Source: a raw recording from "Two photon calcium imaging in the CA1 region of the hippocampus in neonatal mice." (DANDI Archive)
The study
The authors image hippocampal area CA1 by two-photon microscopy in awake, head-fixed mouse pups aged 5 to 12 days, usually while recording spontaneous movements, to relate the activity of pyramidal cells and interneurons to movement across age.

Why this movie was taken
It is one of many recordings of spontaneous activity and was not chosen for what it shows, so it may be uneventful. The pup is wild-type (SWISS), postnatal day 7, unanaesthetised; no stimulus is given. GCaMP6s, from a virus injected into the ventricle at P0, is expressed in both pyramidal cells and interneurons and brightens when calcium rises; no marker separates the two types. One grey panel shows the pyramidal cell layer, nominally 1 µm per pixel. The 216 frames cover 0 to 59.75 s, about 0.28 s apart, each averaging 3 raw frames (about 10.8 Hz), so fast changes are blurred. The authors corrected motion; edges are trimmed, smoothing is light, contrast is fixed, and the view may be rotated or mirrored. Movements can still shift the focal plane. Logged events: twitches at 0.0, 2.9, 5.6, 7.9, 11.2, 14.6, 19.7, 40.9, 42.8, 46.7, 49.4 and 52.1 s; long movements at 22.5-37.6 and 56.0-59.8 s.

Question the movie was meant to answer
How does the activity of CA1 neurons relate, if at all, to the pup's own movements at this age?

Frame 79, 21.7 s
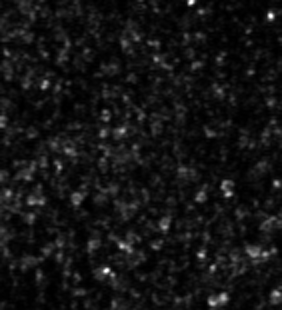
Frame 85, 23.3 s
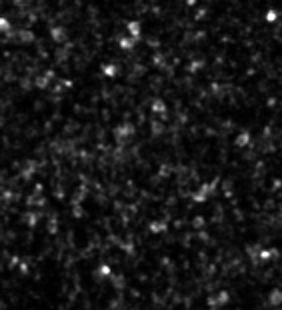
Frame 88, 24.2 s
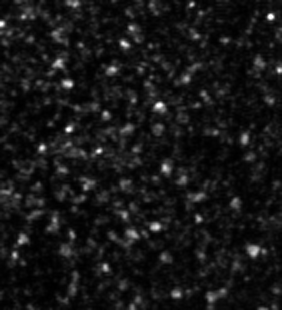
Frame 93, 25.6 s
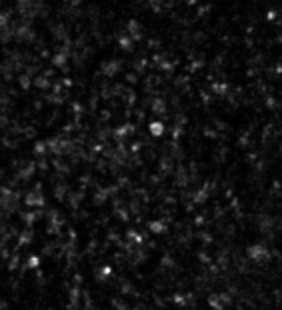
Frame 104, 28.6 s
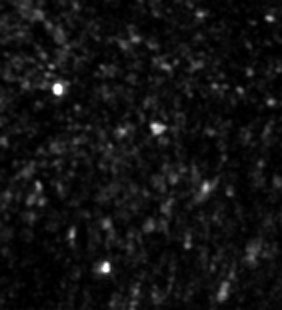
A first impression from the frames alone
Both long movements are bracketed by two successive, largely different groups. Seen: at 21.7-22.2 s one group rises before the onset and a different, broad group rises by 23.1-23.9 s. At 55.0-55.9 s a mainly lower-half group rises before the onset and a mainly central and upper group rises by 56.7-57.8 s. Inference: a preparatory or internally driven volley followed by a sensory-feedback volley would give this doublet, with different cells for each phase. The notes describe each case but not the shared structure. There are only two onsets, the log may be late, and tissue motion inflates the second group.

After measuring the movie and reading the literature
Bursts straddle two movement onsets; meaning unresolved
In one week-old mouse pup, hippocampal cells lit up shortly before and again shortly after both of two logged long movements (2 of 2), with mostly new cells the second time, but bursts throughout this movie share few cells, and the timing evidence is too thin to say that the first burst prepares the movement.

First, the limits. The decisive test, exact movement timing, cannot be run because no raw limb signal is provided; there is no second P7 movie with a long movement; and the test for cells that skip the second burst failed its control at one onset.

CA1 at this age works in brief population bursts; 17 are detectable in this minute. The reader's observation is right in its visible part: at 2 of 2 long movements a burst comes before the logged onset and another after it, peaking at 21.95 and 23.62 s around 22.5 s, and at about 55.6 s and, gradually, 57.0-58.1 s around 56.0 s. The second burst recruits mostly new cells, 66 of 68 and 60 of 63.

That the groups are mutually exclusive is not shown. First-burst cells were still bright when the second began (46 of 47 and 26 of 26). A full artificial repeat went unnoticed at 22.5 s and was noticed at 56.0 s. Different bursts also share few cells everywhere in this movie: overlap is 0.66-0.71 of chance whether bursts are under 2.5 s or over 6 s apart, and at long intervals half-strength artificial repeats were detected. New cells in the next burst therefore do not by themselves mark movement phases.

Timing is suggestive but thin. Both sides are raised at 2 of 2 long movements and 0 of 11 twitches here, and at 6% of arbitrary times; the joint shift test gives p = 0.009. Windows were chosen after seeing the events. In two other pups (P8, P9), 0 of 3 long-movement onsets show a discrete doublet, though one lies in raised activity, and 0 of 5 unclassified movements do. Against a chance reading, two other P7 pups show raised activity before and after twitches (4 of 7 on both sides), as broad swells rather than doublets.

Processing matters. Averaging three raw frames blurs timing to 0.28 s, finer than the roughly 0.5 s lead, so it cannot create two bursts but limits ordering. The one-minute excerpt limits the sample to two onsets. Motion correction does not fix focus; blur and dimming at 57.5-58.9 s may inflate the later group. Pooled image blur follows the log by 0.28-0.56 s, weakly against a late log.

The nearest paper opened, the source (PMC9363116), plots activity around movement at P7, gives a median 60% post-movement share and notes an unexplained pre-movement rise at P12. In the passages read it does not compare cell identity across onset. A burst train overlapping movement remains the leading reading, at about 55%; cause and mechanism are untested.

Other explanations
(1) Real activity build-up or arousal around movement onset, without a dedicated cell set for each phase: about 20%. For: P7 twitches in two other pups; the paper's P12 build-up about 1 s before movement. Against: pre-log rates are not raised at other pups' long (0.80, p 0.63, n = 3) or unclassified (0.69, p 0.75, n = 5) movements, nor at this pup's twitches without 19.7 s (0.95, p 0.58).
(2) Late log or unlogged small movements, making the first burst post-movement: about 12%. For: onsets labelled by hand; P7 pre-log rises. Against: pooled over 13 events, an image-blur proxy peaks 0.28-0.56 s after the log (p 0.00, 0.02). It is at most 0.5 sigma at 22.5 and 56.0 s individually, and limb movement need not move the brain, so this is weak.
(3) Preparatory volley then feedback volley in different cells: about 8%. For: timing above, new cells. Against: n = 2, post-hoc windows, no discrete doublet at 3 other onsets, low sharing general; the paper says corollary discharge should lead by much less than about 1 s.
(4) Focal-plane change as the main cause: about 5%. For: blur at 57.5 s (2.7 sigma; anisotropy 1.46), correlation to the median down to 0.51-0.55, synchronous dimming at 24.7 and 58.9 s. Against: correlation falls as far near 19.5-20 s outside a long movement. May inflate the second group.

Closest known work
PMC9363116 (opened, passages), nearest: same dataset, CA1 activity aligned to movement, with a P12 pre-movement rise. Differs: counts active cells, not which cells. Left as new: only a possible two-phase, mostly-new-cell pattern at 2 of 2 long movements in one P7 pup.
PMC9762703 (opened, passages): two-photon CA1 network bursts; almost random recruitment at P11, more motifs at P4. Same: little sharing between bursts; differs in age and not aligned to movement.
PMC10217913 (opened, passages): P5-P6 rats under urethane; somatosensory stimuli evoke early sharp waves after 188 ms and they also arise internally. LFP, not cell-resolved.
PMC11082381, PMC6374346, PMC6281370 (not opened, search openings only): entorhinal drive, bilateral synchrony, and corollary discharge in precerebellar nuclei.

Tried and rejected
Onset-position overlap (0.06 against 0.14 expected) as proof of distinct groups: rejected, since the injection control failed at 22.5 s. Pooled pre-log peak over all 13 events: carried by 19.7 and 22.5 s. My earlier statement that the coincidence is probably chance was softened after the 2/2 against 0/11 contrast and the P7 twitch result in other pups. Residual registration shift as a movement clock: too small after correction. Spectral blur: useful only pooled, since activity changes it too. First script failed on a library argument.

